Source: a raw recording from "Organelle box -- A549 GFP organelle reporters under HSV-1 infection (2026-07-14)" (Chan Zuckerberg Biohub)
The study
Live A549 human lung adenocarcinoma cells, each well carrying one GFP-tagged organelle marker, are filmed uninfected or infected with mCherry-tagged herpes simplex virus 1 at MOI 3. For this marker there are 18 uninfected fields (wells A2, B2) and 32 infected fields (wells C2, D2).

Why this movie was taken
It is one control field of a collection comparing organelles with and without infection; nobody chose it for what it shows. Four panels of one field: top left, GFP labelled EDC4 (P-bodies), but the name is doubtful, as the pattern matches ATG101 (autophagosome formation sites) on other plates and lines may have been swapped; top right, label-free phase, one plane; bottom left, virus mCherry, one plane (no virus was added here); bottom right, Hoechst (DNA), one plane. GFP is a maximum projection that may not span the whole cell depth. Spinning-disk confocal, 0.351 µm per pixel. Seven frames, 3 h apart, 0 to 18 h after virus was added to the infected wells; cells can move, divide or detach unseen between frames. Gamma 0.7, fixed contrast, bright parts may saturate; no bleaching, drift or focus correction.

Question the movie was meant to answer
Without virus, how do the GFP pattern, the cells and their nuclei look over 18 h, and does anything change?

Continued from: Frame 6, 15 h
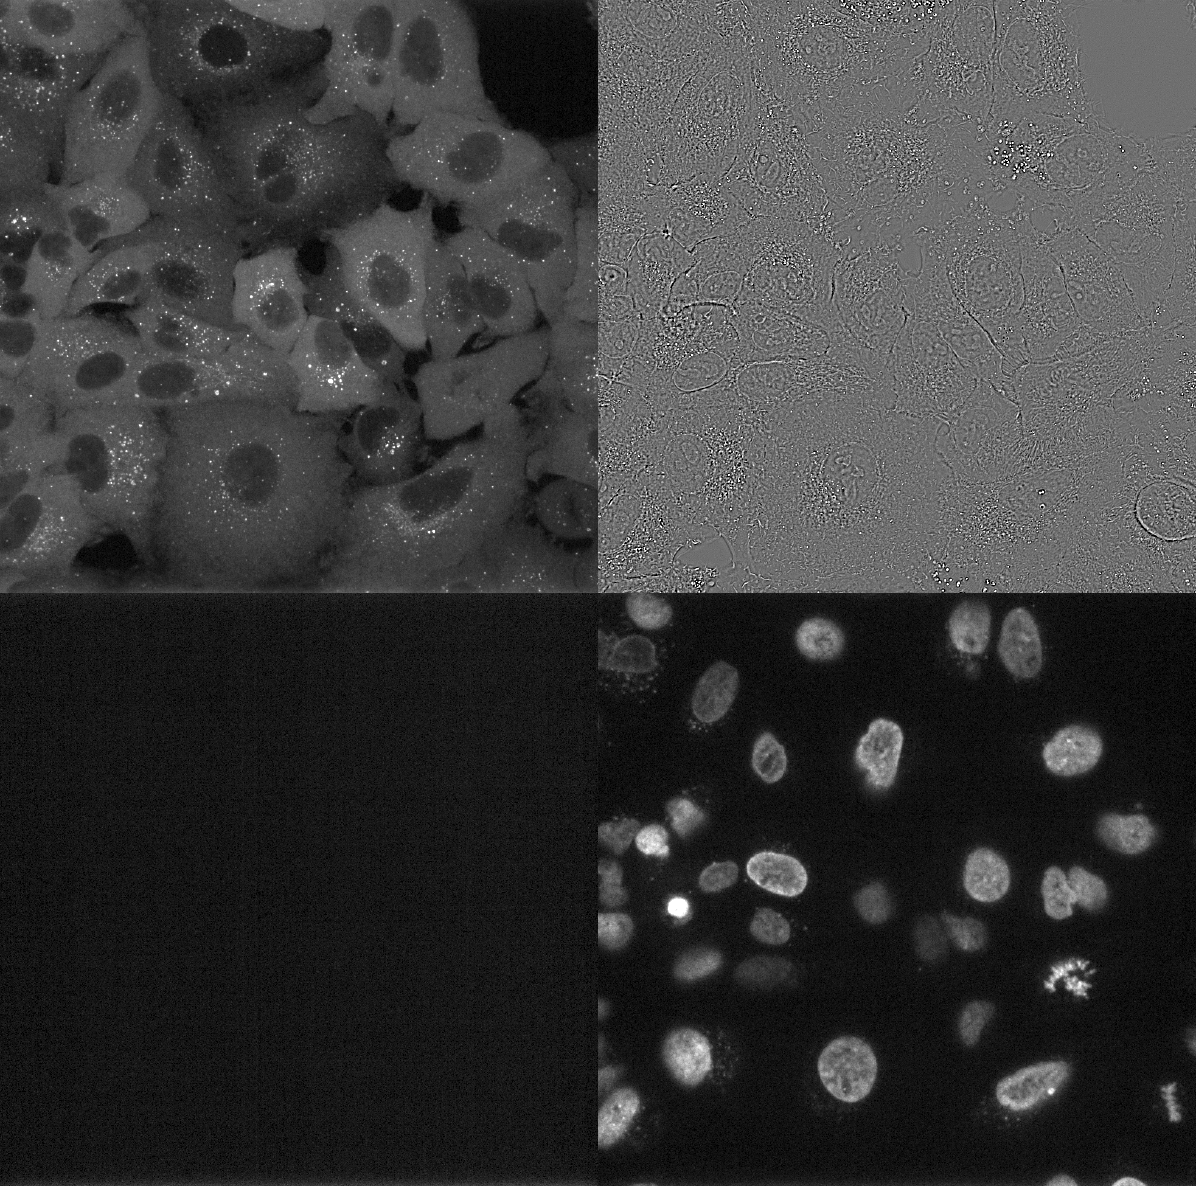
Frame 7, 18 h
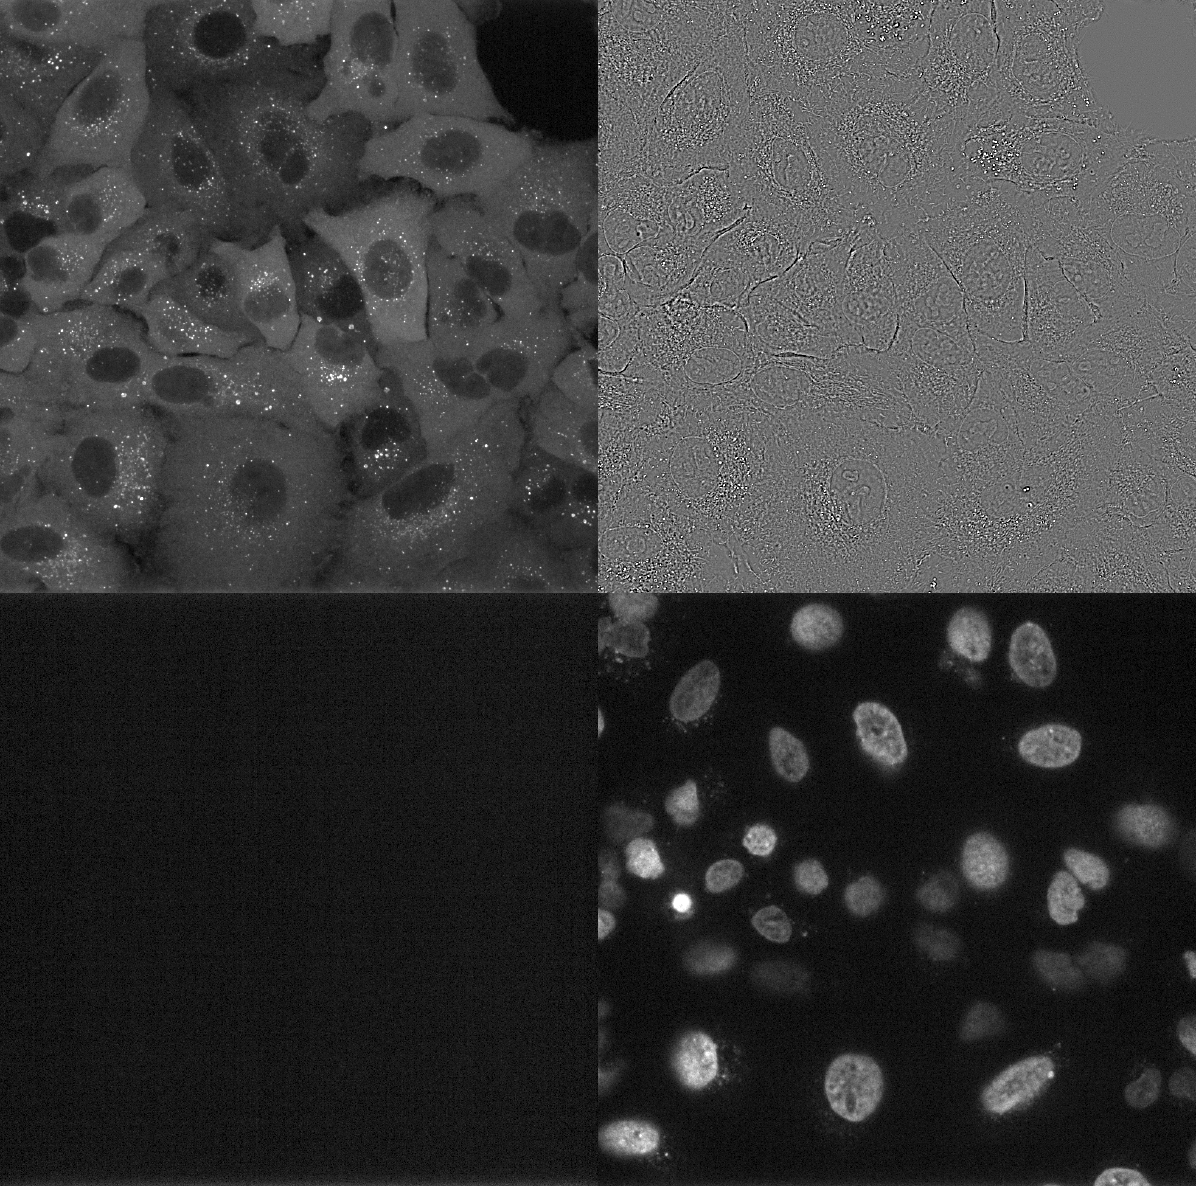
Both mitoses caught at 15 h have run through to early G1, and puncta have returned in both pairs. Near the lower right corner, two small nuclei replace the metaphase plate and bright clusters lie beside them. The prometaphase cell has given two adjacent, lobed nuclei that again exclude GFP, each with a puncta cluster on its outer side, facing away from its sister; puncta have risen from about 5 to 18, near the mother's 22. The mitotic decline therefore reverses within 3 h. No clear boundary is visible between these two nuclei, so their cytokinesis is uncertain.

A third division passed entirely between frames: left of the former central gap, one bright oval nucleus has become two small, round ones, both with nearby puncta. The first daughters' nuclei remain adjacent, with a phase edge still between them.

Proliferation and spreading have closed most gaps, cells now covering about 95% of the field against 57% at 0 h, though the cell-free upper right corner remains. The pyknotic sphere persists. Interphase cells keep perinuclear puncta, at a density that has drifted little since 3 h but lies about 40% below 0 h. This control's main changes are thus an early fall in puncta, division, crowding and limited death. The marker's identity stays unsettled; mCherry remains blank.

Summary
These uninfected A549 cells remain a growing, motile epithelial culture in which the tagged protein is shared between a diffuse cytoplasmic pool and puncta, often beside the nucleus. Puncta density falls by about 30% between 0 and 3 h, then drifts only slightly. Division repeatedly remodels both pools: envelope breakdown lets diffuse GFP enter the former nuclear space, puncta become sparse, and reforming nuclei exclude GFP again. The 0 h metaphase cell produced two nuclei by 3 h. A cell in anaphase at 6 h reached early G1 by 9 h, at least three cells divided between 9 and 12 h, and the prometaphase and metaphase cells of 15 h had paired nuclei by 18 h. Division and cell entry raised the visible nuclei, counting those cut by the edge, from about 25 to more than 40, and cell cover rose from 57% to about 95%. Death was limited: one pyknotic sphere, out of view at 6 h, keeps nearly the same place and is probably a single remnant throughout. mCherry stayed blank.

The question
The movie answers this largely. Interphase cells keep diffuse GFP, mostly dark nuclei and perinuclear puncta from 0 to 18 h, and most nuclei remain smooth and oval. The clear changes are an early loss of puncta (0 versus 3 h), crowding (0 versus 18 h), division (0, 6, 12, 15 and 18 h) and transient loss of puncta in mitosis, best shown by 12, 15 and 18 h together. The early loss recurs in three other control fields from both wells, so it must not be credited to the virus; infected wells should be compared at matched time, density and cell-cycle stage. The projection may miss some puncta. The movie cannot identify the marker as EDC4 or ATG101.

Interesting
1. Puncta decline in mitosis and recover within 3 h, in both cells caught at 15 h and in the 6 h anaphase cell; the first daughters recovered more slowly. This could mean mitotic dissolution or suppressed assembly. P-bodies (PMC3534667) and ATG13 puncta (PMC7138195) both do this, so it does not separate the candidates. Rounding may hide some puncta, but the still-flat prometaphase cell argues against that alone. Full-depth imaging every few minutes, with DCP1A and ATG13 co-staining, would test this and identify the marker.

2. Interphase puncta fall in the first 3 h without virus, while diffuse GFP drops only about 6% and puncta stay sharp. Recovery from handling, a medium or temperature change, or continued spreading could each cause it; the fall is clear, its cause unknown. Filming before and after a mock medium change would test this.

3. The large flat cell's nucleus enlarges from about 320 µm² at 3 h to 420 µm² at 18 h without dividing. It may be growing, flattening, delayed in G2, polyploid or senescent. The enlargement is clear, but Hoechst signal in the single plane does not rise with it, so extra DNA is not shown. A FUCCI reporter, full-depth DNA measurement and senescence staining would distinguish these.

